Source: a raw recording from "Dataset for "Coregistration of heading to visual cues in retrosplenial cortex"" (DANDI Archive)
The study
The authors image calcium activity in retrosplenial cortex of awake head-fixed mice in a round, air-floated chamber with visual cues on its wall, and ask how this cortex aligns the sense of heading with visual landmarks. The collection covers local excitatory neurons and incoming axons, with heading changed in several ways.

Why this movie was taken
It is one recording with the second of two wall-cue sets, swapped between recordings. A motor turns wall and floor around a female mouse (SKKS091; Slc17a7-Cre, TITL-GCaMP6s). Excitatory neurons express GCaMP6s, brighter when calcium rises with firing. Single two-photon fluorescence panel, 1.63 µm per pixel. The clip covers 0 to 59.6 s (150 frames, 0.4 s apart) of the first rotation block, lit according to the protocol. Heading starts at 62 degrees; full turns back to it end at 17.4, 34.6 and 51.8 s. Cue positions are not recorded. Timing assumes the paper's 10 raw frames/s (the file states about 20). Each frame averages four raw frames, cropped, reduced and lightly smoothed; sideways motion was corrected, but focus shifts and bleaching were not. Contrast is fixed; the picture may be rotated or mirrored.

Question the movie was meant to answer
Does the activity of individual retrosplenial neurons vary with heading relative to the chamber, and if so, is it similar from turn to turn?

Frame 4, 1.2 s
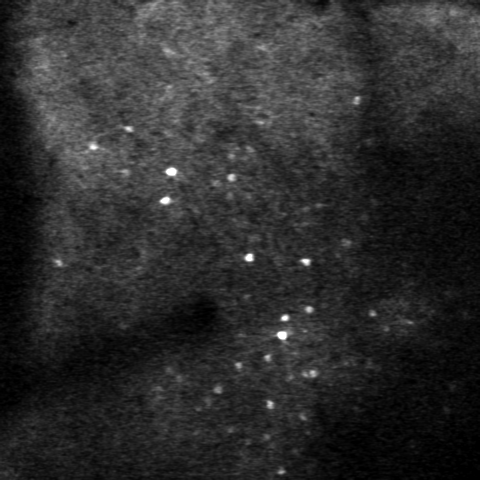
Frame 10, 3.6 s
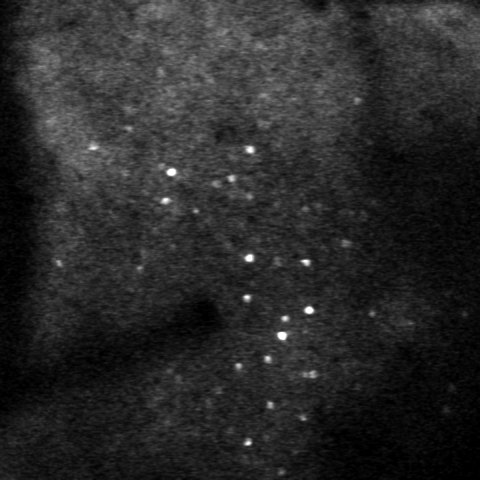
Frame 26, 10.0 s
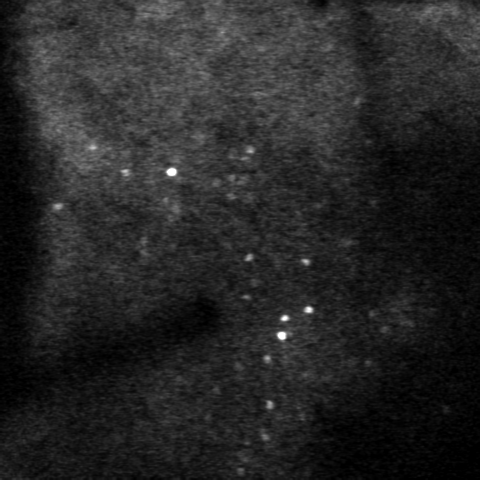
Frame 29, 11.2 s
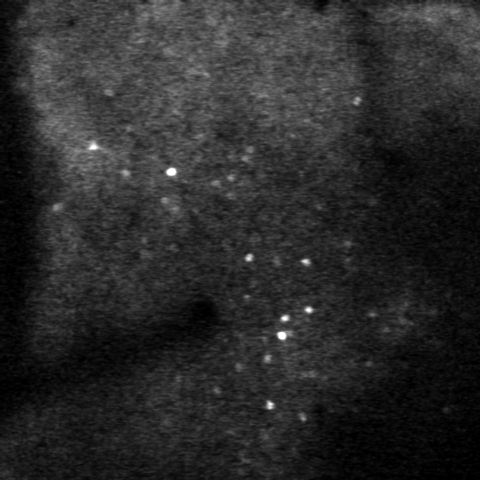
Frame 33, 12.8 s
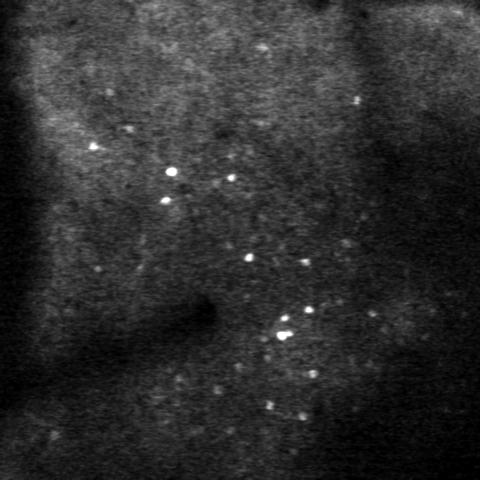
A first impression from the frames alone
One edge neuron recurs roughly every 8-12 s, following the shared neuropil rhythm and not the 17 s turn. Seen in the sheets: this neuron is clear at about 1.2-1.6, 12.8-13.6, 20.4, 28.8-30.4, 38.8-40.8 and 47.6-50.8 s, and weak or absent between. The first five episodes sit close to the neuropil rises the notes list (1.6, 12.8, 20.8, 29-32, 41 s); the sixth comes when no rise was listed. Each turn therefore contains about two episodes at shifting headings. Established: cortex and arousal fluctuate slowly, near 0.1 Hz, in awake mice. Inference: this excitatory cell may report an infraslow brain state that runs independently of heading. The notes treat its episodes as separate edge-cell events. About five intervals in one cell remain weak evidence.

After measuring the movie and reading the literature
A retrosplenial neuron brightens with its neighbours' shared activity
One mouse brain cell flashed six times in a minute, mostly when the surrounding tissue also brightened, as 17 other cells of 125 did at least as clearly by a simple cutoff, but one minute shows no true rhythm and cannot rule out a link to the turning walls.

What could not be tested comes first: no dark or stationary blocks, pupil, movement or full-length recording were available, so the cause of the shared fluctuation is unknown.

The cell and its six episodes are real. It sits above and to the edge side of the bright pair and brightens roughly two- to threefold around 1.6, 13.2, 20.4, 28.8-31.6, 40.0 and 47-51 s. Focus, neighbour and background checks do not account for this, although the focus index dips in the 40 s episode.

Its tie to shared activity is real. Correlation with neuropil away from all active cells is 0.60, and stays 0.60 when heading terms are removed. It is 0.65 and 0.59 in the two halves. Neuropil from the five other movies gives -0.04 to 0.20, and none of 200 discs placed off cells exceeds 0.5. The tie is loose, though: it explains about 35% of the variance. All six episodes start near a neuropil rise, but most of the sixth comes without raised neuropil, and the 54 s rise has no episode.

The tie is common. Eighteen of 125 cells here exceed 0.5, and 41 of 635 in the five other movies, 35 of those in another recording of this mouse. By a permissive test 177 of 635 cells elsewhere are coupled, against 4-11% when movies are swapped.

The rhythm is where the claim fails. Five intervals of 8.0-11.6 s give an autocorrelation of 0.39, nominally unlikely, but this is the most periodic of 125 cells, and 3 of 635 elsewhere are as regular. The neuropil it is said to follow is barely periodic (0.13), and no other movie shows the rhythm across its cells.

Independence from heading is not established. One preferred heading is not seen, though three turns give little power. Half a turn lasts 8.6 s, and onsets two to six fall at 114-144 degrees modulo 180. The first onset and the silence after 52 s break that pattern, a 9.3 s rhythm would imitate it 28% of the time, and these walls carried four different quadrants. Two-per-turn heading still explains 9% after neuropil is removed.

The best account (inference) is ordinary population coupling in this one cell. The nearest known result is PMC6458908, which shows single neurons coupled to slow population activity that follows arousal. Shared neuropil activity is known too (PMC5519560). What is left is one more example in retrosplenial cortex. The first reader's timing and neuropil link hold; the infraslow, heading-free state signal remains a guess.

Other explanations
1. Two responses per turn, to wall features or two headings, alone or on top of shared activity (about 17%). For: half a turn is 8.6 s; onset headings 2-6 fall at 114-144 degrees modulo 180 (doubled-angle vector 0.94 for five, 0.72 for six); two-per-turn heading explains 19% of variance, rank 6 of 125, still 9% after neuropil is removed. Against: first onset at 70 degrees; no episode at 52-60 s although 125 degrees passes again; peaks scatter (0.46); p 0.04-0.28 depending on the null, and a 9.3 s rhythm aligns this well by chance 28% of the time; permuting episodes gives p 0.14; four different quadrant stimuli, not a twofold pattern. Removing heading terms leaves the neuropil coupling intact, so this rival cannot replace it.
2. Infraslow oscillator near 0.1 Hz, independent of heading (about 8%). For: best frequency 0.106 Hz, 39% of variance, against 19% for the exact half-turn terms. Against: weak neuropil rhythm, choice of 1 from 125, 0 of 5 movies.
3. Artefact: focus, drift, bleed-through (under 5%). Against: focus index 0.714 in and 0.721 between episodes (frame sd 0.02), steady neighbour r -0.27, episodes survive ring weights 0-3, non-cell discs. For: focus index correlates -0.34 with the cell and falls to 0.686 at 40 s; dropping 37-44 s leaves r 0.52.
4. One preferred heading (under 2%). Turn-to-turn correlation 0.01-0.06, p 0.25-0.29. The test gave 0.6-0.7 for other cells, but only 6.4% of 125 pass p<0.05, so its power over three turns is poor and this is weak evidence.

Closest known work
Nearest: PMC6458908 (opened). Mouse prefrontal units couple to local population rate at 0.1 Hz and below, largely following arousal (pupil). Same: one cell following a shared slow signal. Differs: area, spikes, long recordings, pupil measured. What is left as new here: only one more example, in retrosplenial cortex during wall rotation.
PMC5519560 (opened): V1 neuropil is coherent over at least 200 um and its shared component is related to mean somatic activity. Differs: V1, gratings.
PMC7438634 (opened): locomotion modulates single retrosplenial neurons in both directions, even in darkness. Same area and method; an unmeasured possible driver here.
PMC9761682 (opened): twofold and fourfold directional tuning in rat retrosplenial cortex; bears on rival 1, differs in free movement and compartments.
PMC10082791 (source, opened): bimodal landmark cells under symmetric cues; this recording used four different quadrants.
PMC10238096, PMC8853659 (abstracts only): arousal signals across dorsal cortex, diverse pupil coupling.

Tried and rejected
Matching the cell to rec_16005678 of the same mouse: a patch around the vessel end matches (r 0.71) but cell patches disagree on the shift; two candidates gave neuropil r 0.56 and 0.30, autocorrelation 0.12 and 0.28, not used. rec_16005682 showed no match.
Twofold-symmetric cues as the cause of two episodes per turn: weakened by Methods.
Neuropil as a common half-turn response: two-per-turn heading explains 15% of neuropil variance here, 18% in rec_16005629, 0-9% in four others: neither excluded nor general; but coupling stays 0.60 without it.
First version counted coupling in other movies at nominal p<=0.01 without calibration; swapped movies give 4-11%.
Data preparation: averaging four raw frames (0.4 s) cannot create 8-12 s intervals or link a cell to neuropil 120 px away; gamma was inverted; one fixed contrast applies. A few saturated pixels (0.05%) could only clip peaks. The 60 s excerpt and the picking of one cell could produce the apparent rhythm. If the file's 20 frames/s were right all times would halve, including the turn.

